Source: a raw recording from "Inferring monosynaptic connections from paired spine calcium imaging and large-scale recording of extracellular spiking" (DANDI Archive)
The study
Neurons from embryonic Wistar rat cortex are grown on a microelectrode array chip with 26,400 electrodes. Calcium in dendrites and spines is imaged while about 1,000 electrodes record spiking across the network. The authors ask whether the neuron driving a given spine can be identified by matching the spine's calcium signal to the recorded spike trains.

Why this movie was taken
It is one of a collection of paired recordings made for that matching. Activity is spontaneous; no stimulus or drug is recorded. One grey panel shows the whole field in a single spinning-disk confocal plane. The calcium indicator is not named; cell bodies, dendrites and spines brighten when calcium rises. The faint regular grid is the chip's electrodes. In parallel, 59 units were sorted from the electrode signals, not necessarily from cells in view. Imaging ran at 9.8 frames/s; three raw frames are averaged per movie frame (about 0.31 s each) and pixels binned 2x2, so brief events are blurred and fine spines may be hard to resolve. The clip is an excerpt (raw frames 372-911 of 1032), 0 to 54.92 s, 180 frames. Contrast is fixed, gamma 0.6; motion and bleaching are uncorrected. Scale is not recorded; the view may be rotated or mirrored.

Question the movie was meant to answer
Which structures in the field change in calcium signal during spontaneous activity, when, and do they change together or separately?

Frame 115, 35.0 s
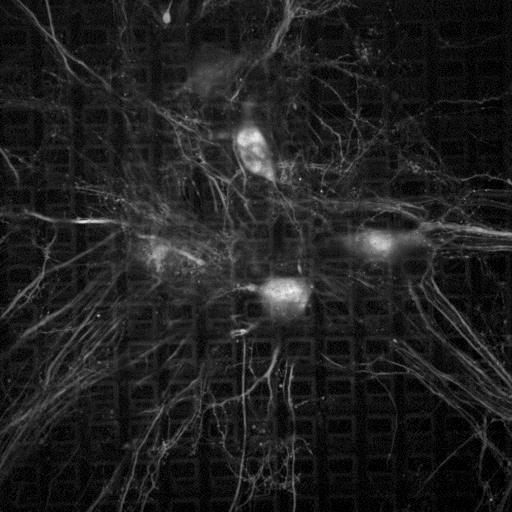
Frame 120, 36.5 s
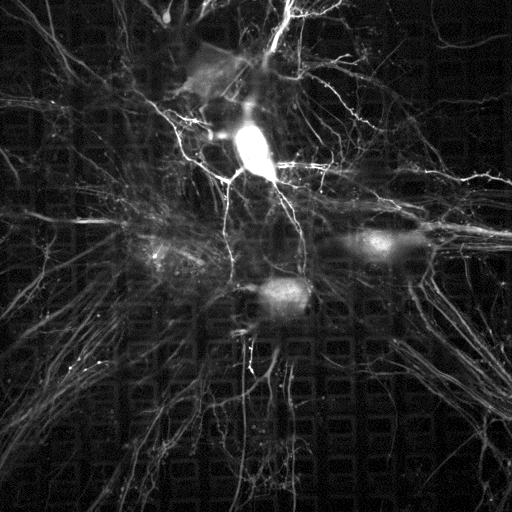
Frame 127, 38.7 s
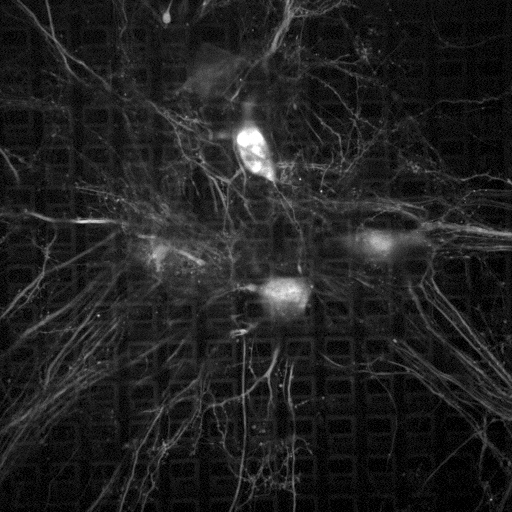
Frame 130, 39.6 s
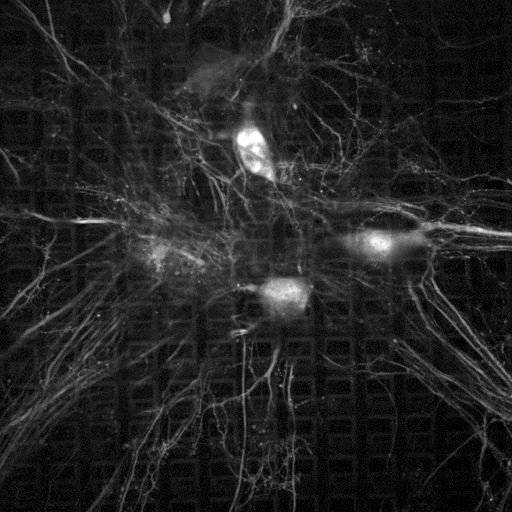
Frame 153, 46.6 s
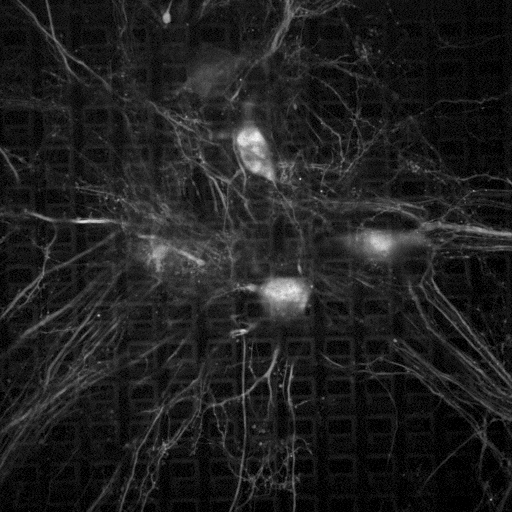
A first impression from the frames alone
The elongated neuron takes its largest calcium loads in partial network events, not in the broad bursts. At 36.5 s and 40.8 s the elongated soma saturates and its whole arbor lights up. In those events the round soma stays silent and the beads over the left-hand cell barely respond. In the broad burst at 44.2 s, between these and the next full burst, it does not respond at all. Its load therefore does not scale with how much of the field is active. Established: dendritic calcium spikes and high-frequency trains load far more calcium than a few spikes, and inhibition can gate them. Inference: the cell is either driven by a particular subnetwork, inhibited during broad bursts and released in partial ones, or an intrinsic burster. The thin dendrites clear quickly and the pattern repeats, which argues against damage.

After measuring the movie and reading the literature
One neuron's biggest calcium surge skips the crowd
In one of 20 network events, one neuron had a calcium rise about twice its next largest while few of the other visible cells and fibres were active, although otherwise its calcium mostly grew with how widespread the activity was.

The claim that survives is small: in 1 of 20 network events, one neuron took a calcium load about twice its next largest while little else in view was active. The tests that would make it a class, recurrence over the full recording and event-specific sorted units, could not be run, and the second cited event failed as an outlier.

What is seen. At 36.5 s the elongated soma, apical trunk and whole arbor brighten together. In dendritic pixels that never clip, against adjacent background, the rise is 336 units; the next is 149. Breadth elsewhere is 0.21 of the broadest burst; the round soma is flat and the bead region weak. It stands off the line relating load to breadth in all eight measures (corrected p 4e-4 or less), though I tested an event already noticed.

What is not. At 40.8 s the same arbor lights at 0.42 of that size, about equal to the cell's best broad burst (0.72-1.04 by measure; corrected p = 1). Broad bursts at 5.2 and 54.3 s, whose peak frames were missing from the stills, drive the cell strongly. Soma load follows breadth over all 20 events (rho 0.72), and closely in the eight of breadth 0.45 or more (0.90-0.98), though overlapping neurites probably contribute. The 44 s event is partial (0.26). Six of 11 narrow events leave the cell silent.

Data handling. Clipping understates the peak. Averaging three frames blurs timing and changes peaks, but three-frame integrals give 2.8-fold in unclipped arbor and soma. Excerpting could make a commoner event look unique, or a chance one look special; I cannot tell. Drift is at most 0.1 px.

Cause is untested. I favour event-specific drive (about 50%): the onset lies on a network peak, and a dim neighbouring soma also peaks then but has other events of its own at 27.9 and 42.8 s. An intrinsic burst or plateau (35%) fits nearly as well. Slower decay fits a longer train, or dye saturation. Inhibition that gates the cell off in broad bursts is disfavoured by its rising response.

None of five other movies shows such a cell, in a coarse test on few cells. The source paper was not found. Nearest opened work reports that culture bursts draw on varying sub-populations (PMC4815764); large single-cell transients (PMC8387150) and variable population coupling (PMC13171287) are also known. What is left is one event in one neuron, seen across its whole arbor.

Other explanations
1) Intrinsic burst or plateau in this cell triggered by ordinary input, about 35%. For: a single event twice the next, slower decay, small or no responses in most other partial events. Against: 40.6 s, with the same breadth, is only 0.42 of it (141/336), so not all-or-none; timing on a network peak fits both accounts. Not separable without this cell's spikes or membrane potential.
2) Inhibition or depolarisation block limiting the cell in broad bursts, about 10%. For: broad-burst loads stay below 36.5 s. Against: they rise with breadth (rho 0.90-0.98, n = 8), opposite to a simple gate. Needs patching with and without GABA-A block; not possible here.
3) Artefact, neuropil overlap or damage, under 5%. Drift at most 0.1 px; adjacent-ring subtraction and unclipped pixels keep it; the three-frame integral keeps it, so onset phase within an averaged frame is not the cause; the cell responds normally at 47.8 and 54.2 s. Neuropil overlap inflates broad-burst loads and probably part of their correlation with breadth, which counts against my reading that the cell scales with breadth.
4) Breadth here is one field of view. Unseen cells may have been active at 36.3 s. By recorded spikes the cell's rho is 0.45-0.66. Cannot be excluded.

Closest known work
Nearest: PMC4815764 (opened at passages): dissociated rat cortical cultures on a 4096-electrode array; bursts come in repeating spatiotemporal classes built from sub-populations, similar patterns appearing successively. Same: preparation, variable burst membership, state-dependence. Differs: population spiking, not one cell's whole-arbor calcium. Left as new: one cell's largest dendritic load, in one event, with little of the field active.
PMC8387150 (opened at passages): CA3 neurons in vivo have heterogeneous, sometimes large and prolonged calcium transients, attributed to complex spike bursts and possibly dendritic spikes or plateaus. Differs: in vivo hippocampus; no comparison with network burst breadth in the passages read.
PMC13171287 (opened at passages): 'soloists' and 'choristers', citing Okun 2015; coupling can change with condition. Differs: firing rates in macaque.
PMC6214252 (opened at passages): fraction of neurons in culture bursts grows with age, about 20% to nearly 80%. No single-cell load against breadth in the passages read.
PMC9399774 (opened at passages): cortical cultures, electrodes and calcium; transient size and firing tied to survival. Different question.

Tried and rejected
Tests the claim needs that could not be run: recurrence in the full 1032-frame recording, sorted units specific to the event, patching with and without GABA-A block, onset order below 0.3 s. Only frames from raw 372-911 were available, averaged and clipped.
Background ring near the soma as an unsaturated proxy: rejected, it follows the rest of the field (rho 0.97). First cross-movie test: discarded, no partial events found and only 3-4 events in three movies; redone with listed spike peaks. Post-load exhaustion for the silent 43.9 s event: not favoured, 38.9 s gives arbor contrast 22, like 24.6 s (21) and 32.4 s (24). Lower-left puncta as this cell's boutons: left open, they also respond in broad bursts.
Measurements against my reading that 54.2 s matches or exceeds 40.6 s: template fit gives 0.41 for 40.6 s and 0.37 for 54.2 s; soma minus halo gives 361 each at peak and 631 against 606 integrated. Hence 'about equal'. My earlier statement that two events were outliers is withdrawn for 40.6 s.

